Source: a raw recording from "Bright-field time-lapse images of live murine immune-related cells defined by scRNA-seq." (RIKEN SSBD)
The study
Single live mouse cells were filmed in bright field, then isolated by an automated cell picker and profiled by single-cell RNA sequencing, which gave each cell its type. One set covers three cell lines (T cell, leukemia, hematopoietic progenitor); another covers primary blood CD4+ T, CD8+ T and B cells.

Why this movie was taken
It is one of many single-cell recordings, made so that label-free images can be paired with a sequencing-defined type. This cell was assigned to the T cell line; the three lines were apparently imaged as a mixture (inferred from the file name). Nikon Ti2-E, 20x objective, one focal plane, greyscale. There is no fluorescent marker: brightness is optical contrast and depends on focus. 30 frames, 1 min apart, 0 to 29 min. Field 32 x 32 µm, enlarged 4x to 0.08 µm per pixel, with fixed contrast and no frames dropped or averaged. The crop appears re-centred on the cell in each frame, so travel across the dish cannot be read. No treatment or control is recorded; medium, temperature and substrate are unknown. The movie was not chosen for an event and may be uneventful.

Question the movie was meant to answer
What do the outline, size and internal texture of this unlabelled cell look like over 29 min, and do they change?

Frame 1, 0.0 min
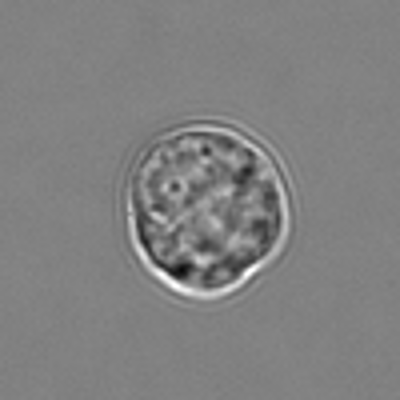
The system is a single mouse T cell-line lymphocyte, typed by sequencing after filming. In lymphoid lines like this, a large nucleus usually fills most of the cell, leaving a thin shell of cytoplasm with mitochondria, vesicles and lipid droplets. Beneath the membrane, a contractile actin-myosin cortex balances internal pressure: even tension keeps a suspended cell round, while local weakening or contraction makes blebs, bulges or a polarised, crawling shape. With no stimulus recorded, the movie probes how steady this baseline is, through outline, size and refractile texture.

At the start the cell is rounded and unpolarised, about 12.5 by 14 µm, large compared with a resting blood T cell and consistent with a growing, cycling line. Its continuous, sharp edge and dense, varied interior suggest an intact cell, with no sign of bleb clusters or collapse. The cortex is not quite uniform: a shallow dent on the lower flank sets off a broad, low bulge, perhaps from local differences in tension. Small dark bodies, one ringed by a bright halo, are probably vesicles or droplets near focus. An oblique pale line crosses the interior and could be a nuclear edge or fold, but no complete nuclear outline is resolved, so cell-cycle stage cannot be assigned.

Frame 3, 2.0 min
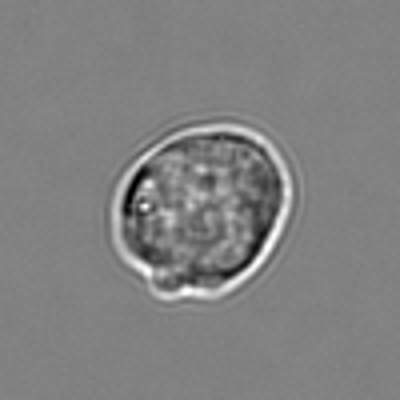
The T cell's cortex is active rather than static: within a minute, the broad bulge on the lower flank becomes a distinct knob about 5 µm wide, with an indentation on each side. By 2 min a smaller lobe, about 3 µm wide, stands about 20 degrees further round the cell, while the body has become slightly oval. Local actomyosin contraction probably pinches the base while pressure pushes cytoplasm outward, and the cortex then draws part of it back. The knob is granular, so it already holds cytoplasm and perhaps organelles, unlike the clear, newly detached membrane of a typical fresh bleb. It could be a maturing bleb or a short-lived, uropod-like rear.

The cell probably rolls as well. A bright vesicle or droplet on the adjoining side, if it is the same one, shifts round the cell by about 15 degrees in the same direction as the knob, and the long axis swings that way too. The lobe is therefore more likely the same knob, carried round and shrinking, than a second protrusion, although one-minute sampling cannot prove it. The bright body also moves nearer the membrane and gains a neighbour. The oblique pale line is gone, which weakens its reading as a stable nuclear edge, but rolling or refocusing could hide it.

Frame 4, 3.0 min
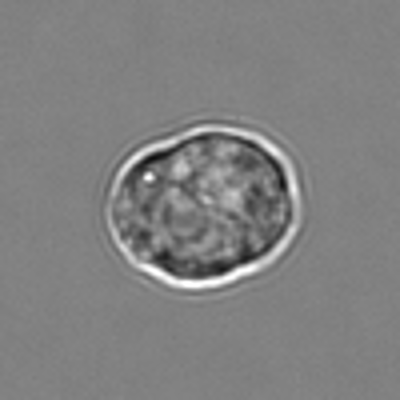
The T cell loses its small notched lobe within this minute, and the deformation spreads over more of its surface. The lower flank becomes smooth with a strong edge and a broad, shallow bulge, while a shallow dent forms on the upper flank. Beyond that dent, the adjoining end of the cell swells by up to about half a micrometre into a broad, granular bulge with a thinner edge. The body is now a wavy oval of about 15.5 by 13 µm. Cortical actomyosin may have pulled the lobe in as tension shifted elsewhere. In other cells, blebs grow in 10-30 s and retract over 1-2 min (PMC4632591), so a bleb could vanish between two frames here.

Rolling is a strong alternative, because the long axis swings a further 30 degrees or so in the same direction as in the previous minute. The lobe may have been carried into the broad granular end and widened, so its loss cannot by itself tell a bleb from a uropod. The outline stays continuous, with no fragments left outside, which argues against shedding or collapse.

Inside, only one of the two bright bodies near the side membrane remains distinct. A rounded, smoother area with arc-like borders appears off-centre, beside a thin oblique line. These could be nuclear substructure or a nuclear fold, but rotation or defocus could equally have brought them into view.

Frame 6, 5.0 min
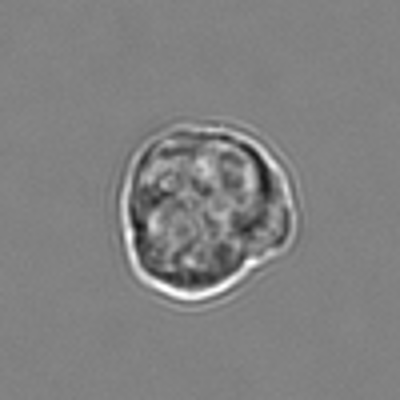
The T cell briefly evens out its surface, then sets off a new lobe, so cortical tension is being redistributed rather than settling. By 4 min the upper dent has gone and the body is nearly round, with one blunt corner on the lower flank. Within the next minute, a lobe about 8 µm wide stands out on the adjoining side, with a sharp notch at its lower end. The lobe's outer edge barely advances, and the cell is about half a micrometre narrower at that level. The lobe is therefore shaped mainly by the deepening notch and by dense contents drawing inward, probably through local actomyosin contraction, rather than by membrane pushing far out.

A dark arc about 2.5 µm beneath the lobe's edge continues the curve of the main body. This could be cortex left behind as membrane separates from it, as in blebs of other cells, or just the border of the nucleus- and organelle-rich interior. Granules at the lobe's lower end suggest that some cytoplasm lies inside it. The refractile vesicle fades to a ring but stays in nearly the same place from 4 to 5 min, so large rolling is less likely to explain the lobe. Repeated, relocating lobes favour blebbing-type activity over a fixed uropod. The coarser interior and thinner edge could partly reflect a focus shift.

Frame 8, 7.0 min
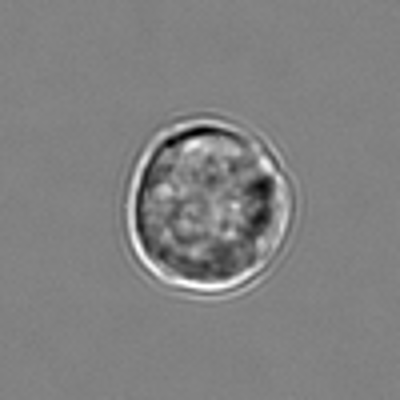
The T cell keeps blebbing: it retracts or flattens one lobe while pushing out others, and stays nearly round. By 6 min the side lobe of the previous frame is reduced to faint, poorly defined material beyond an interrupted edge, probably thin membrane folding back or a lobe lying out of focus. At the same time a low shoulder about 4 µm wide swells on the opposite upper flank, holding one refractile granule and bordered inside by a dark arc. By 7 min this shoulder has been absorbed, and a smooth, pale cap about 7 µm long and 1-1.5 µm deep covers the original side.

The cap looks clearer than the granular lobe at 5 min, as expected of a fresh bleb filled with fluid before organelles enter. The dark patches beneath it could be old cortex or the edge of the organelle-rich interior. Activity returning to this side suggests a locally weak cortex, although rolling is possible. The edge is continuous again at 7 min, which argues against lasting rupture.

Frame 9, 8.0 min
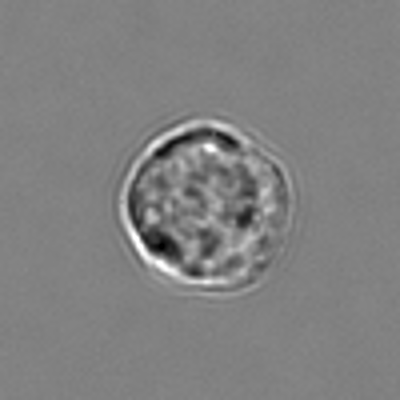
The T cell's pale cap deepens and spreads along the cortex instead of retracting. It becomes a crescent up to about 2.5 µm deep that runs from a shallow notch on the upper flank around the same side to the underside. The whole cell widens by only about 1 µm at that level, so much of the extra depth comes from the dense interior drawing back from the surface. Membrane may still be peeling from a weak cortex at the cap's margin while pressure drives cytoplasm in, but inward contraction of the body beneath it would also deepen the crescent. The crescent now holds small granules, especially toward its lower end, as expected when a clear bleb fills with cell contents. A broken pale border beneath it continues the curve of the main body and could be old cortex or the edge of the organelle-rich interior. The thin, faint outer edge suggests a shallow or slightly defocused lobe.

On the opposite lower flank, the cell's edge flattens and a dark patch about 3 µm across appears beneath it. This could be organelles gathering there, but rolling or a focus shift could also have brought it into view. The outline remains closed, so the cell still appears intact.

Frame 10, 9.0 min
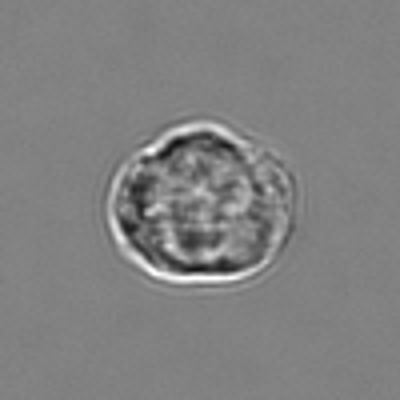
The T cell draws in the lower part of its crescent-shaped bleb while bulging on the opposite side, so cortical deformation is being redistributed again. The thin membrane along the underside is gone, replaced by a smooth, sharply defined edge. The upper part of the crescent persists as a granular lobe beside its notch, suggesting cytoplasm and perhaps organelles remain inside it.

Across the cell, a rounded shoulder now swells about 1 µm beyond the former edge, below a new notch. The body becomes a wide oval of about 14.5 by 12.5 µm. Contraction of the recovering cortex probably raises pressure and pushes contents toward a weaker site, though rolling could also bring a lobe into profile. The shoulder already contains granules, with an irregular dark band inside it that may be old cortex or clustered organelles.

The compact dark patch on this flank breaks up, weakening its reading as a stable organelle cluster. A pale U-shaped border appears deeper inside, but too little is resolved to call it nuclear. The outline still looks intact.

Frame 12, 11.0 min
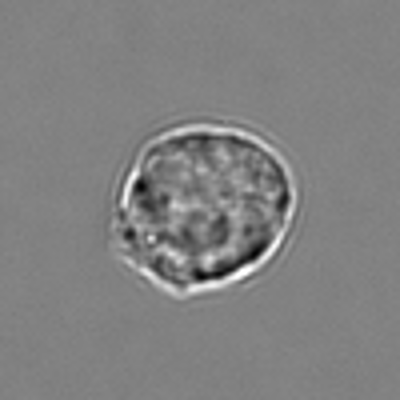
The T cell finishes reabsorbing its crescent-shaped bleb, and its protrusive activity stays on the opposite flank, near where the shoulder had swelled. At 10 min the crescent's granular lobe already has a sharp edge. A dark arc about 1 µm inside it could be old cortex, with new actomyosin probably assembling under the membrane outside it. By 11 min arc and notches are gone and this side is smoothly rounded, as expected of a cortex under even tension again.

Meanwhile the upper part of the shoulder draws in, leaving a low lobe about 4 µm wide on the lower flank. Its faint, interrupted edge suggests thin or defocused membrane, and a dark granule inside suggests that cell contents have entered. A straight edge runs from the lobe to a new pointed corner, probably where membrane is folded or tethered. A refractile vesicle or droplet near the lobe's base shifts only about 1 µm between 10 and 11 min, which makes large rolling less likely. Overall size is little changed, about 14 by 13.5 µm.

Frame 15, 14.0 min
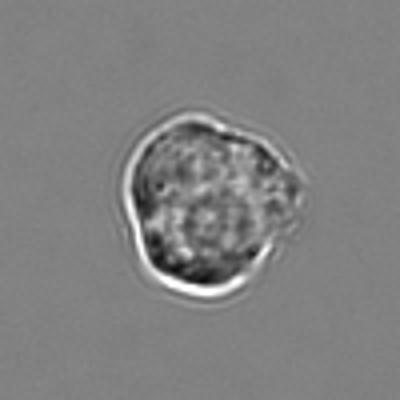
The T cell switches its blebbing back to the flank that had looked smooth at 11 min, so that recovery of even tension was brief. By 12 min a low, granular lobe with a thin edge has appeared there, behind a sharp notch, while the lower-flank lobe persists across the cell. Because both are visible together, rolling of a single lobe cannot explain the switch. The older lobe then shrinks to a thin strip and is gone by 14 min, leaving a sharp edge and a shallow concavity, probably where the rebuilt actomyosin cortex has contracted.

That contraction may help push contents toward the weaker flank. At 13 min a clear rim about 1.5 µm deep lies outside a row of dark granules, as expected of membrane newly lifted from the cortex. By 14 min it is a ragged, granular lobe about 6 µm wide, suggesting cytoplasm has entered. Its interrupted edge could be folded or defocused membrane, so rupture cannot be inferred. The rounded area deeper inside, about 5 µm across, could be nuclear substructure, but is not resolved.

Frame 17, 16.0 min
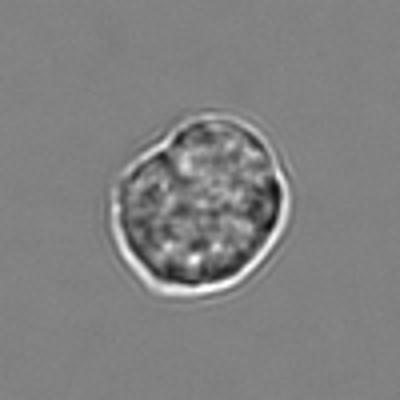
The T cell consolidates the ragged lobe, then draws it in while the adjoining upper flank swells. By 15 min the lobe is a closed dome lined with dark granules. This supports the earlier view that its broken edge was folded or defocused membrane rather than rupture. Actomyosin has probably reassembled beneath that membrane. The upper flank already has a thin, faint edge at 15 min, and by 16 min it forms a granular dome about 9 µm wide and 3 µm high, while the former lobe site is nearly smooth. The concavity across the cell also fills out.

Contraction at the old site probably helped push contents toward weaker cortex, although rolling could have carried a similar-sized lobe around. Bright bodies remain along the lower flank, making a large in-plane turn less likely. A short dark line runs inward from the dome's sharper notch, perhaps folded old cortex. With only a slight kink opposite, this is not evidence of a division furrow. Overall size stays about 14 µm.

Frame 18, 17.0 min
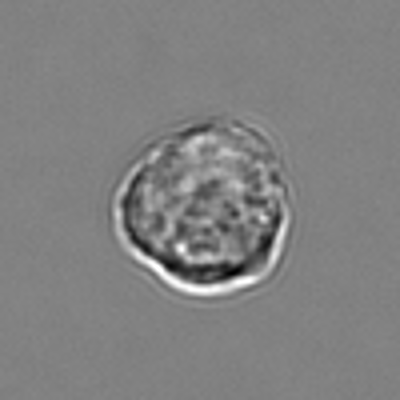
The T cell absorbs the dome into its body while small deformations appear across the cell, so tension is again being redistributed without net growth. The notches beside the dome disappear, its crest drops by less than 1 µm, and the neighbouring flank fills out to form a broad curve. Actomyosin has probably pulled the dome partly back and smoothed its neck. The dark line running inward from the notch is gone too, which fits a transient fold or old cortex and further weakens a division reading.

The upper edge is now thin and interrupted above granular contents. It could be a cortex still rebuilding, but defocus or tilt would look similar, so this is not evidence of rupture.

Opposite, a shallow dent and a blunt corner frame a low bulge. A smooth, granule-free wedge about 2 µm wide fills the corner outside a dark band, perhaps membrane just lifted from the cortex. A bright vesicle or droplet, possibly the same one, lies about 1.5 µm from its former place, so modest rolling remains possible.

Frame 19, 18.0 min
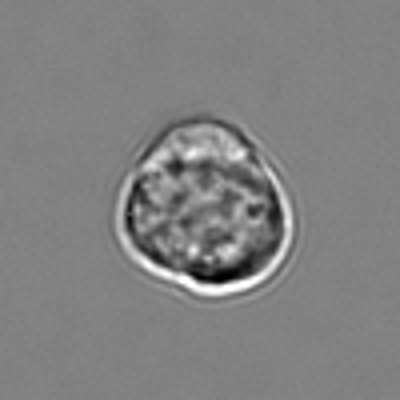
The T cell bulges again at the upper flank where it had just drawn a dome in, so that retraction was incomplete or brief. The body tapers into a broad cap about 10 µm wide and 3 µm deep, but its crest advances only about 0.5 µm. Most of the new shape comes from straightened shoulders and reorganised contents, not added size, and the cell still spans about 14 µm.

The cap is paler and less granular than the body, with an irregular dark band at its base. That band could be old cortex or the front of the organelle-rich interior, held back as fluid fills the cap. The cap's edge is now continuous, further weakening rupture at 17 min, though its different contrast suggests it lies at another height.

Opposite, the blunt corner rounds out and its clear wedge disappears, probably as the cortex recovers, while a small notch sharpens beside it. One bright vesicle or droplet shifts only about 1 µm, arguing against large in-plane rotation. A single cap does not establish stable polarity.

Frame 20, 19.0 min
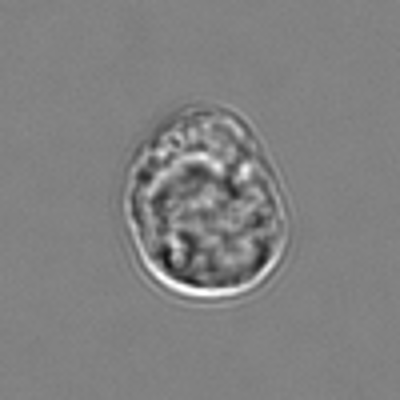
The T cell elongates as contents fill its cap, instead of drawing the bulge back in. The body narrows from about 14 to 13 µm while lengthening to about 15.5 µm. With projected area nearly unchanged, this fits redistribution rather than growth. Cortical actomyosin probably contracts along the sides and opposite end, where the notch has smoothed into an even curve, and drives cytoplasm toward the weaker cap. The formerly pale cap, now up to 4 µm deep, is crowded with small granules along one side, as expected when vesicles and organelles follow fluid into a maturing bleb.

A continuous bright arc, about 6 µm across, now separates the cap from the body. It could be old cortex left at the bleb's base or the front of a large nucleus, but the lower boundary is not resolved. The thinner side edges and new texture suggest some focus shift or tilt. The cell looks more polarised, but one minute cannot distinguish stable polarity from another transient bleb.

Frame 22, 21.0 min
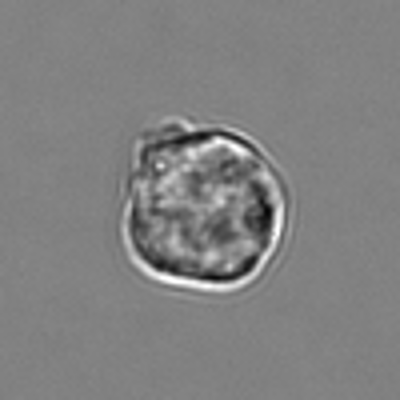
The T cell pulls its cap back in within two minutes, so the elongation at 19 min was another transient bleb rather than stable polarity. At 20 min the cap has narrowed to a granular knob about 4.5 µm wide. Across the cell, the lower flank has meanwhile swelled slightly, with a thin, faint edge over granular contents. By 21 min the knob is gone from the crest, and the flank has regained a sharp edge with a dark patch beneath it. Actomyosin has probably reassembled and contracted at both sites.

A thin lobe about 4.5 µm wide and 1-1.5 µm high remains beside the former cap, outside a dark border that continues the body's curve. It could be leftover cap membrane or a fresh bleb lifting off.

The bright arc at the cap's base breaks up and then disappears, favouring transient old cortex over a nuclear front, though refocusing could also hide it. The body rounds to about 13 µm; its smaller projected area could reflect thickening or tilt, so volume loss cannot be inferred.

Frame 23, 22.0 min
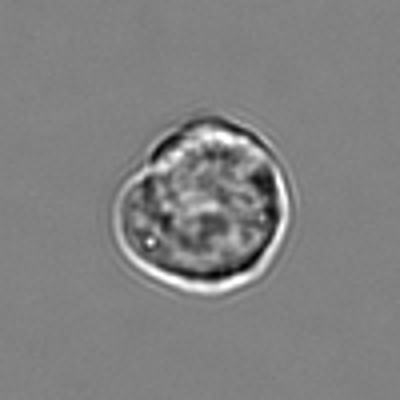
The T cell closes its thin upper lobe and becomes a broader body with a rounded bulge about 7 µm long on the adjoining flank, below a single sharp notch. Granules and a bright vesicle or droplet fill the bulge, so it looks like a mature bleb already loaded with cytoplasm. The irregular row of dark patches about 3 µm inside its edge could be old cortex or clustered organelles.

Rolling is a stronger alternative here than in most earlier intervals. If they are the same structures, two bright bodies and the dark patch across the cell have all shifted around the cell in the same direction, by roughly 30 to 75 degrees. The thin lobe may therefore have been carried round as it filled, rather than replaced by a new bleb.

The body again spans about 14 µm, which supports thickening or tilt, not volume loss, at 21 min. Its edge is smooth and continuous, so the cell still looks intact.

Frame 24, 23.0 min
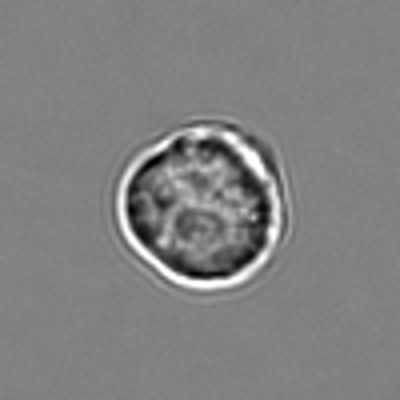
The T cell draws in its granule-loaded bulge within this minute and rounds up to about 13 µm, so even a filled bleb can be retracted quickly. The sharp notch opens into a gentle curve, and the flank gains a strong, continuous edge, probably because actomyosin has reassembled beneath the membrane and contracted. The two bright bodies each shift only about 1 µm or less, so large in-plane rolling is unlikely this time. The one in the former bulge blurs, so it has probably changed height or gone out of focus.

Across the cell, a faint film up to about 1 µm deep now lies outside the strong edge of the upper flank. It could be membrane just lifting from its cortex, or a shallow lobe at another height.

Deeper inside, an oval about 4 µm across with concentric borders sits where a dark patch lay before. It could be a nucleolus or nuclear fold, but no nuclear outline surrounds it. The smaller projected area again fits thickening or tilt, and a focus change may add to it, so volume loss cannot be inferred.

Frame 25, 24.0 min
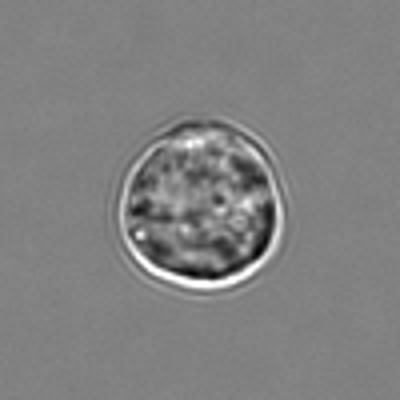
The T cell stays nearly round, about 13 µm across, but shifts its surface activity from the side of the upper flank toward its crest. The faint film seen at 23 min no longer stands apart. Its outer margin now blends into the cell's outline, and only a faded stretch of the former strong edge remains inside it. This fits a shallow bleb filling while old cortex breaks down beneath it, although a focus change could also dim that edge.

At the crest, a low cap about 5 µm wide and 1 µm high has a thin, faint edge over bright granules, so contents probably already press against weak cortex there. The opposite flank rounds out and keeps a strong edge, consistent with a recovered cortex.

A small dark granule near the centre barely moves, arguing against large in-plane rolling. A bright body near the lower flank sharpens about 2 µm closer to the membrane, if it is the same one. The concentric oval is gone, which weakens its reading as a stable nucleolus or nuclear fold, but refocusing could hide it.

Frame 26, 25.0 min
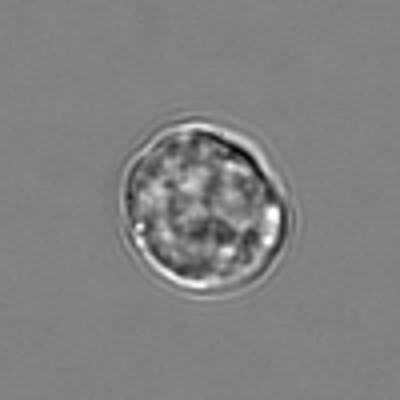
The T cell pulls its crest cap back and shifts its weak, bulging surface to the opposite lower flank, so the recovery there at 24 min was brief. Over the former cap, the edge is strong again and the adjoining upper flank has flattened. Actomyosin has probably reassembled there and contracted, with a shallow dent on the cap's other side perhaps part of the same tightening.

Across the cell, the formerly strong edge gives way to a low bulge about 6 µm long with a thin, faint margin. Two intense spots joined by a paler band lie about 1 µm inside. They could be vesicles or droplets pressed outward, but similar bright material lay under the crest cap at 24 min, so some of it may be old cortex or the border of the cell contents rather than granules.

The bright body on the far flank shifts less than 1 µm and gains a close neighbour, making large in-plane rolling unlikely, though tilt remains possible. The cell still spans about 13 µm, favouring redistribution over growth.

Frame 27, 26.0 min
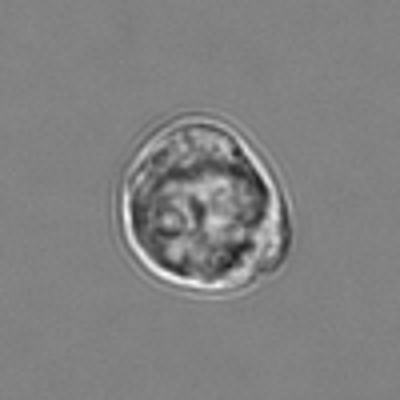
The T cell turns its low bulge on the lower flank into a distinct lobe about 6 µm long, with a sharp notch at its lower end. The lobe's outer edge advances only about 0.5 µm, so the shape change comes mostly from a tightening neck, probably by local actomyosin contraction. Fine granules fill the lobe, suggesting that cytoplasm has entered. The two intense spots have become a paler, granular strip, which weakens their reading as stable droplets, though refocusing could dim them.

The crest also swells again: the shallow dent beside it fills out, and a pale, granular dome about 4 µm deep lies above a dark band. That band curves around toward the lobe's base, so it could be the border of a large nucleus or of the denser cell contents, or old cortex; it does not close into a nuclear outline. A ringed body about 3 µm across appears deeper inside, possibly a vacuole or nucleolus. The bright pair on the far flank is lost, so rolling or tilt cannot be excluded.

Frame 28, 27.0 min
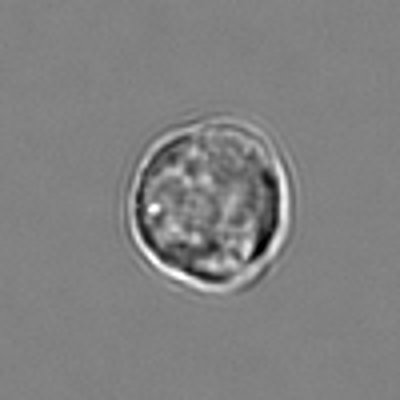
The T cell draws its notched lobe back in within a minute, while the weak stretch of surface at the crest shifts toward the upper flank above the lost lobe. Where the lobe stood, the flank now has a strong, continuous edge with a dark band about 8 µm long beneath it. This fits actomyosin reassembling under the lobe's membrane and contracting, although a steeper edge or focus shift could deepen the band. A little faint material remains outside the lower flank, perhaps a last membrane fold.

The crest dome narrows to a low, granular cap about 6 µm wide, with a thin edge and a new notch on one side. As it narrows, the upper flank on the cap's other side swells outward by about 1 µm, so contents squeezed from the lobe may be filling this neighbouring weak site; a small roll of the dome could look similar. The dark band at the dome's base is gone, which weakens its reading as a stable nuclear border.

An intense spot about 1 µm across appears 1.5 µm from the former ringed body. If they are the same, the ring was probably a defocused droplet or vesicle rather than a nucleolus. The cell narrows to about 12.5 by 13.5 µm, but tilt or thickening could explain this without volume loss.

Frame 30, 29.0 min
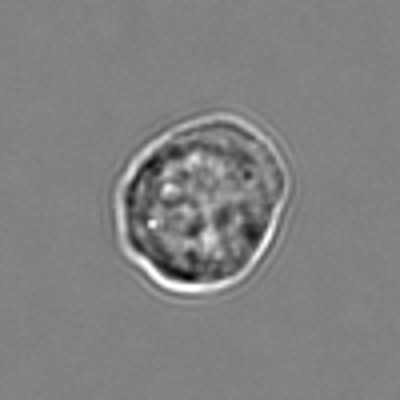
The T cell keeps blebbing to the end of the movie, tightening its weak crest and then giving way there again. At 28 min the crest has a strong edge, probably because actomyosin has reassembled beneath it, while a low knob remains on the lower flank and the side edge looks faint and doubled. By 29 min those two sites have firmed and the knob is gone. A pale crescent about 10 µm long and up to 2 µm deep now spans the crest and adjoining flank, ending at a corner. The dark arc beneath it could be old cortex or the border of dense contents.

A small dark granule shifts about 1 µm and a bright body, if it is the same one, about 1.5 µm, making large in-plane rolling unlikely. The concentric texture at 28 min is gone, suggesting refocusing or tilt rather than nuclear change.

Over 29 min the outline and texture change repeatedly, yet the cell ends intact at about 13.5 by 14 µm, without visible division, fragmentation or lasting elongation. One asymmetry does last: the edge is stronger along the lower side than the upper in nearly every frame, so a persistent, subtle polarity remains possible. Without a control, baseline blebbing cannot be separated from mild stress.

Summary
This T cell-line lymphocyte behaves as a pressurised body inside a contractile shell. Where the actin-myosin cortex weakens or detaches, internal pressure probably pushes membrane out as a bleb. Contents enter, and a rebuilt cortex then pulls it back. That mechanism is known from other cells; here only its shape changes are visible. In other cells blebs expand in 10-30 s and retract in 1-2 min (PMC4632591). In cultured mouse cytotoxic T cells, blebs appeared only after Arp3 depletion and took 19 s to expand and 32 s to retract (PMC7028084). Features that last 2-4 min here are slower, or are successions of blebs that one-minute sampling cannot separate.

The cell began nearly round with a shallow dent (0 min), formed a knob that shrank and was lost, probably while the cell rolled (1-3 min), and set off a side lobe behind a notch (5 min). A clear cap appeared at 7 min, deepened into a crescent at 8 min, and was reabsorbed by 11 min. Blebbing returned to that flank at 12-14 min and continued as an upper dome from 16 min. The cell stretched to about 15.5 µm at 19 min, then rounded to about 13 µm by 21 min. After another bulge, partly explained by rolling (22 min), it was compact at 23 min, shifted lobes between crest and lower flank (24-28 min), and ended with a fresh crescent at 29 min. It neither divided, fragmented nor stayed elongated.

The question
The movie answers this clearly for outline, partly for size and texture. The outline is rounded but changes almost every minute: dented at 0 min, crescent-bearing at 8, bulging at 17, compact at 23 and crescent-bearing again at 29. The cell's dimensions range from about 12.5 to 15.5 µm, and its projected area by about 7% either side of the mean, without a lasting trend (about 12.5 by 14 µm at the start, 13.5 by 14 at the end); one focal plane cannot give volume. The interior stays granular, with dark patches and refractile bodies, but in most intervals its fine pattern no longer matches the previous minute better than frames far apart do. Focus, tilt and real movement cannot be fully separated, and no complete nucleus is resolved. One cell cannot show whether this behaviour marks its type; three other cells of the line ranged from smooth and round for 20 min to almost continuously protruding.

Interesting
1. Blebs recur on the upper and adjoining flank (8, 17, 23 and 29 min), while the lower edge is stronger than the upper in 29 of 30 frames. A fixed weak patch of cortex should turn with the cell, yet the bias keeps its direction through apparent rolling (1-3 and 22 min). Slow polarity, contact with the dish or uneven light around this cell are alternatives. Two other cells of the line show the bias elsewhere, so a tilt common to all fields is unlikely. Confidence: high for the bias, low for its cause. Test: image labelled actin, myosin and ezrin in 3D, with the cell's travel recorded.

2. An inner arc often lies beneath a lobe or cap (5, 8, 19, 29 min) and later breaks up or disappears. At 5 and 8 min the dense interior drew inward more than the outer edge advanced. The arc could be old cortex being dismantled, or the border of nucleus and organelles. Another cell of the line shows a similar bright arc beneath a broad cap. Confidence: moderate that the arc is real, low on identity. Test: membrane, F-actin and DNA dyes at intervals of a few seconds.

3. Lobes sometimes switch flanks as others retract (11-14, 24-26 min), suggesting pressure coupling across the cell. Chance timing or rolling could mimic this. Confidence: low. Test: correlate bleb timing in many cells, with and without blebbistatin, and compare osmotic and imaging conditions to check for stress.

